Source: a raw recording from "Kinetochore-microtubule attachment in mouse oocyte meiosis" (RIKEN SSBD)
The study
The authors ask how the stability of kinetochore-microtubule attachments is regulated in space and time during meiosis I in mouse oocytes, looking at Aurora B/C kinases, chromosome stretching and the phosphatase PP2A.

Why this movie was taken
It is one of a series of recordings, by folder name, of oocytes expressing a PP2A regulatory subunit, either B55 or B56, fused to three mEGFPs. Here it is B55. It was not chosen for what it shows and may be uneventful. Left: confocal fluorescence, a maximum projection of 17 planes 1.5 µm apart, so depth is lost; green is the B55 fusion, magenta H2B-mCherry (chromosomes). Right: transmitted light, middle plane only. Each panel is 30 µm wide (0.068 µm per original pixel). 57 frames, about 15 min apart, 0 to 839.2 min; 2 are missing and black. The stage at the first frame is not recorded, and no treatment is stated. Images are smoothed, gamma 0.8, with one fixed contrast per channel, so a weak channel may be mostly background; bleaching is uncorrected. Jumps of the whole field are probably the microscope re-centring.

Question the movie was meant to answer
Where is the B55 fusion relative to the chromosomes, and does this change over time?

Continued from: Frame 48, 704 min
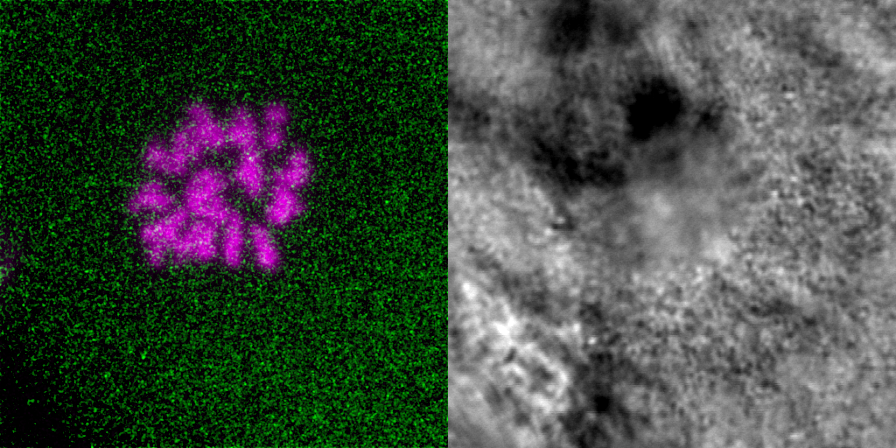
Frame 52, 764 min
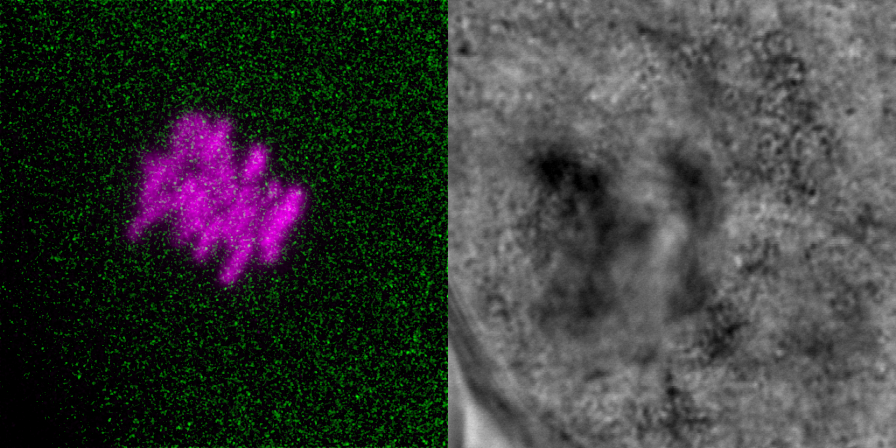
The oocyte now very probably has a bipolar meiosis II spindle and is in late prometaphase or near metaphase II. Its chromosomes change from the rounded array of 704–719 min into roughly parallel rods by 734; by 764 these rods, the longest about 5 µm, share one oblique axis within a ragged band. This supports my earlier reading of an end-on array, now probably tilted toward side view. Cortex and cytoplasmic landmarks shift too, so turning explains much of the change, though sister kinetochores pulled toward opposite poles could also stretch dyads along the axis.

At 749 min one small body stands apart and two rods project; by 764 the isolated body has merged with the group, through congression or overlap. The plate is still uneven, and no second anaphase has begun. In other mouse oocytes, Emi2 holds metaphase II by restraining APC/C. The possible polar body is no longer distinguishable.

The B55 fusion stays faint and diffuse, without persistent foci despite the new alignment.

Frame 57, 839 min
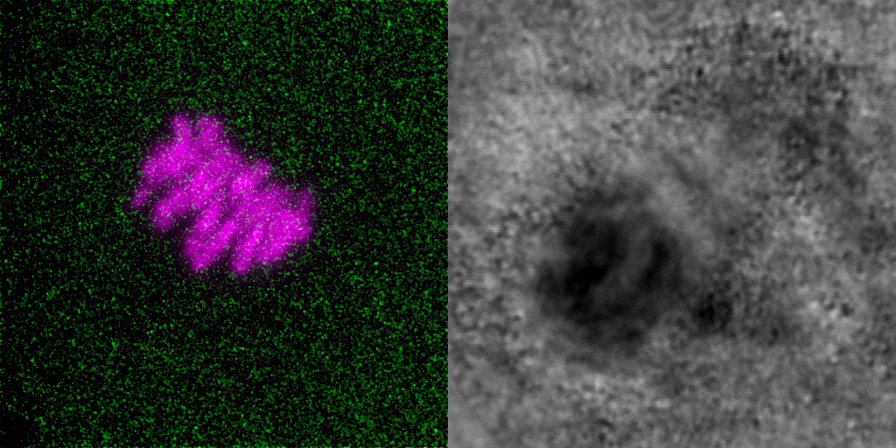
The oocyte is holding its chromosomes in what is probably a metaphase II plate, about five hours after anaphase I began. The parallel rods keep nearly the same axis for 75 minutes, so this alignment is stable rather than a passing view. Individual chromosomes still shift: a body projects from one end at 779 and 794 min, is largely back by 809, and the gap indenting the band's flank at 809–824 min closes by 839. Balanced pulling on sister kinetochores would hold dyads like this. No separation follows, which fits Emi2-dependent arrest awaiting fertilisation, though the recording ends too soon to prove it.

The spindle itself is no longer clear. A dark, rounded body about 10 µm across overlaps one side of the plate; it is probably the droplet, out of focus, which has drifted past the chromosomes since 704 min. Streaks inside it at 839 min are therefore poor evidence for microtubules, and the plate rests on chromosome alignment alone.

The B55 fusion stays faint and diffuse. Through both divisions it gained access to chromosomes without visibly concentrating there, although projection and noise could hide a small bound pool.

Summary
A mouse oocyte stays arrested in prophase I until Cdk1 activity rises; it then divides without rebuilding a nucleus before meiosis II, stopping at metaphase II. Microtubules must attach homologous kinetochores to opposite poles, while Aurora B/C destabilises faulty attachments and phosphatases oppose it.

Here the germinal vesicle broke down between 45 and 75 min, and chromatin condensed into a cluster. Bivalents spread by 150 min and aligned along a visible spindle axis by 255 min. For more than four hours, individual bivalents left and rejoined the group, probably through attachment correction and unequal pulling. Most were parallel by 524 min, and homologues had separated by 539 min, so APC/C and separase had presumably acted. One set lay in a rounded cortical lobe, probably the forming polar body; its separation was not resolved. The retained set stayed condensed, loosened from its rosette at 554 min, and dispersed by 614 min in probable prometaphase II. It regathered by 704 min and held a probable metaphase II plate from about 764 to 839 min.

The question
The movie answers this largely. The B55 fusion is mainly cytoplasmic and largely excluded from the nucleus at 0 min, then surrounds the chromosomes once the envelope opens by 75 min. This change in access is clear. Afterwards it stays diffuse, without visible kinetochore foci or spindle enrichment, around misaligned bivalents (315 min), the separated set (554 min), dispersed meiosis II chromosomes (629 min) and the probable plate (839 min). Bright spots over the chromosomes are no commoner than noise, and two other B55 oocytes look the same. By contrast, an oocyte expressing the B56 fusion shows many discrete foci on its chromosomes from mid-prometaphase I, so this kind of recording can reveal recruitment. Overall B55 brightness falls through meiosis I, dips at 539 min, partly recovers by 584–629 min and falls again from 704 min; bleaching and imaging depth probably explain most of this. Projection through 17 planes, noise and dimming could hide a small bound pool, and no kinetochore marker is present. Localisation alone cannot show whether B55 acts on attachments from the cytoplasm.

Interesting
1. Folded envelope-like remnants persisted at 90 and 105 min, after B55 had entered the nuclear space, and were gone by 120 min; two other B55 oocytes show the same. Permeability may be lost well before membranes clear. Confidence is moderate to high; labelled lamin and nucleoporins with dextrans of different sizes, imaged every minute, would test it.

2. A rod still projected poleward at 524 min, yet homologues had parted by 539 min. Anaphase may tolerate an incompletely aligned bivalent, or the rod may have aligned in the unseen interval or only looked displaced through tilt. Confidence is low; faster 3D imaging with kinetochore and Mad2 markers could distinguish these.

3. After anaphase I, the retained set widened from about 10 to 17 µm by 614 min, before regathering, resembling the earlier spreading after nuclear breakdown. Two other B55 oocytes and one B56 oocyte also spread after a compact stage. Assembling meiosis II microtubules may push chromosomes outward again. Confidence is fairly high for real spreading but low for its cause. Tubulin imaging, with brief nocodazole treatment after anaphase I, would test it.

